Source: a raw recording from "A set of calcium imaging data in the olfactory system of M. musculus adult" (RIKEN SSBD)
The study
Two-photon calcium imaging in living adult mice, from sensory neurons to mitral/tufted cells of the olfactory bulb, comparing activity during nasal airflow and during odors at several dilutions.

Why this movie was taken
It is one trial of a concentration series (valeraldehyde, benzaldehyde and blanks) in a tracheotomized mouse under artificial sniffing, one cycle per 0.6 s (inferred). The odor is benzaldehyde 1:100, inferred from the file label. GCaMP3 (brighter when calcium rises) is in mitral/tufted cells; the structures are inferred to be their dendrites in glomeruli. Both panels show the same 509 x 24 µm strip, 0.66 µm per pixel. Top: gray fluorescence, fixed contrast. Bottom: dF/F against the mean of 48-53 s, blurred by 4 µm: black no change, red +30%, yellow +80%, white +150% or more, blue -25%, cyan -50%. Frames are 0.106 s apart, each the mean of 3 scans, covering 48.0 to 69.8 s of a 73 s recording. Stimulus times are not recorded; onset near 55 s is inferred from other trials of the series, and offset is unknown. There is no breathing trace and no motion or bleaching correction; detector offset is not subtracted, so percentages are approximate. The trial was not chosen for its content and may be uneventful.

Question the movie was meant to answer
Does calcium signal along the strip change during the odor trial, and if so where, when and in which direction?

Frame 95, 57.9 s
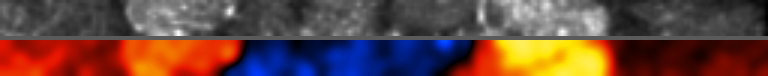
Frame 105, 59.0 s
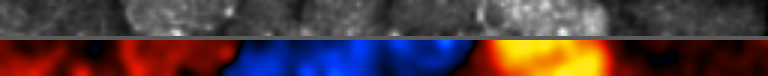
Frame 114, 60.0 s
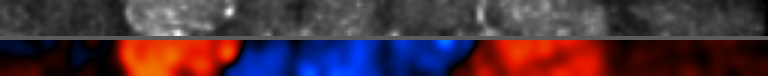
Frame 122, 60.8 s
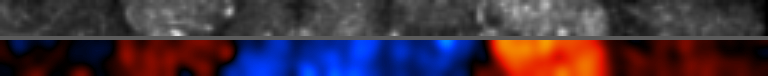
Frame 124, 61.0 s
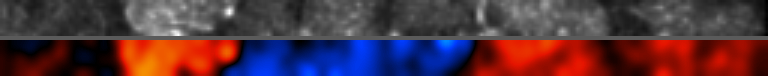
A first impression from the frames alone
Strong excitation turns into suppression and loss of sniff rhythm lasting about 12 s, well beyond the probable odor end. Seen: both early responders rise strongly at 55.2-55.8 s, fall below baseline by about 57.3 s and stay roughly 10-20% low to the last frame. The one that pulsed before odor no longer does so. The central glomerulus joins the suppression but recovers near 61.2-61.4 s, so the trio separates at probable offset. Known: feedback inhibition and receptor-neuron adaptation can both end tuft drive. Inference: the trio holds two kinds of suppression. One is tied to odor presence (central, perhaps inhibition). The other follows a glomerulus's own strong drive and outlasts odor (early responders, perhaps adapted or desensitised input that also removes airflow drive). According to the notes, weaker benzaldehyde repeats the switch and the blank does not.

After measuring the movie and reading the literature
Strong odor silences two glomeruli past odor end
Two spots in a mouse's smell center that answer benzaldehyde first and hard fall almost completely quiet within about three seconds and stay quiet after the odor seems to end, and one of them, which had pulsed with each sniff, stops pulsing.

The cause of this effect cannot be tested in these movies, and every condition is a single trial from one field in one mouse. What is seen is clear.

Two glomeruli respond first to benzaldehyde 1:100. Both leap by 160-210% at 55.3-55.7 s, cross below baseline by 57.4 s and stay at -24 to -29% until the movie ends, deeper than the reader's 10-20%. The right one pulsed with every artificial sniff beforehand. Afterwards its sniff signal (0.17%) lies within the off-frequency null, while other glomeruli in the same frames show 8-9%; 5% of its earlier rhythm would have been detected. The left one was barely sniff-locked, so loss of sniff rhythm is shown for one glomerulus, not two.

The excitation-to-suppression switch repeats in 2 of 2 weaker benzaldehyde trials and is absent in the one blank and, for these two glomeruli, in the one valeraldehyde trial. Fine structure is stable, neighbours keep pulsing, and baselines are back in later-numbered trials, so focus shift, bleaching and averaging are poor explanations.

The glomerulus between them is suppressed by -27, -16 and -4% from the strongest to the weakest dose, keeps a rhythm, and is released near 61.3 s, the inferred odor end. So suppression tied to odor and suppression outlasting it do separate, as the reader proposed.

Does the lasting kind follow a glomerulus's own drive? As a trend, yes: across 24 glomerulus-odor pairs, post-odor rhythm falls with own peak (rho -0.65). As a sufficient rule, no: valeraldehyde drives the right glomerulus as hard and for longer, yet it keeps 66% of its rhythm after odor. In that glomerulus alone, quiet is longest at the dose giving least summed excitation. Rhythm returns earlier at weaker doses in two of three quieted glomeruli, but the left one's fluorescence does not return at any dose, the late responder's timing also fits its own drive, the right one relapses at 1:900, and dose order equals file order.

I lean towards loss of sensory input through receptor-neuron adaptation or depolarization block (about 45%, inferred). Receptor neurons can be silenced this way, air-puff responses included, mainly when OMP is missing, and mitral/tufted suppression usually mirrors reduced glutamate input. Lingering odor and bulb inhibition remain strong rivals. Receptor-terminal or glutamate imaging during clean-air sniffs after odor, with doses shuffled, would decide.

The nearest opened paper, PMC13066794, already reports post-odor suppression lasting seconds in excited mouse glomeruli. What may be new is the near-complete loss of sniff rhythm in one glomerulus. The probable source paper could not be read.

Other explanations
1. Lingering benzaldehyde in nose or tubing keeps the best-matched receptors saturated. For: odor-specific, earlier return at lower dose in R and N. Against: other glomeruli decay promptly at 61.3 s, which fits a fall but not full clearance. Untested. About 22%.
2. Bulb inhibition (intraglomerular or lateral) outlasting odor. For: trend with own drive; C's dose-graded suppression (-27, -16, -4%) may be inhibition, although receptor-level inhibition is also possible; PMC8474650 finds bulb output adapts more than input. Against: C is released at odor end; valeraldehyde drives R as hard without it. About 23%.
3. Mitral/tufted-intrinsic afterhyperpolarization, block or up/down states. For: R's bout and relapse at 1:900, trend with own drive. Against: R with valeraldehyde. About 8%.
4. Focus, bleaching, blood flow, display. Against: sub-pixel stability, rhythm continuing in neighbours, baselines back in later trials, blank flat. There is no red reference or z-stack, so a small contribution to depth is not excluded. About 2%.

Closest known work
PMC13066794 (opened) is nearest: mouse mitral/tufted glomeruli excited by 5 s odors are suppressed for seconds after odor end, and glomeruli suppressed during odor are activated after it. Same: suppression outlasting odor, and its separation from odor-bound suppression. Differs: fixed concentration (it states that concentration scaling remains to be tested); the passages read do not report loss of sniff rhythm.
PMC7198493 (opened): depolarization silencing of receptor neurons, including air-puff responses, mostly without OMP; same mechanism as proposed, other preparation.
PMC8059884 (opened): mitral/tufted suppression mirrors reduced glutamate; biphasic glutamate in 3.5% of pairs.
PMC11908152 (opened): non-monotonic glomeruli explained by inhibition, explicitly not rapid adaptation.
PMC8474650 (opened): output adapts more than input, evidence for a bulb contribution.
PMC13116878 (opened): basal glomerular activity partly airflow-driven.
PMC6666444, Lecoq 2009, 'Peripheral adaptation codes for high odor concentration in glomeruli' (not openable): nearest by title.
PMC4585128 (abstract only): habituation reflects reduced peripheral input.
Left as new, if anything: near-complete loss of sniff rhythm after odor in one glomerulus, with earlier return at the weakest dose.

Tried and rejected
Motion, focus and bleaching as main causes. Detection failure: injected 5% rhythm is always found. Detector offset and choice of sub-region: sign and size hold. My earlier wording that N falls 'rhythm-free': withdrawn; at 1:100 its post-odor rhythm is 1.8%, above the null of 0.7%. My earlier wording that duration tracks concentration better than output: narrowed to R alone, because the trend across pairs and N's own drive point the other way. Longest-silent-run and return times of rhythm for L: not meaningful, since L was barely locked. 'Clean recovery' of R at 1:900: rejected because it relapses. Not runnable here: receptor-neuron or glutamate imaging, GABA block, red reference, longer recording, shuffled dose order. No paper on concentration-dependent loss of sniff locking after odor was found; a check was refused for lack of quota.

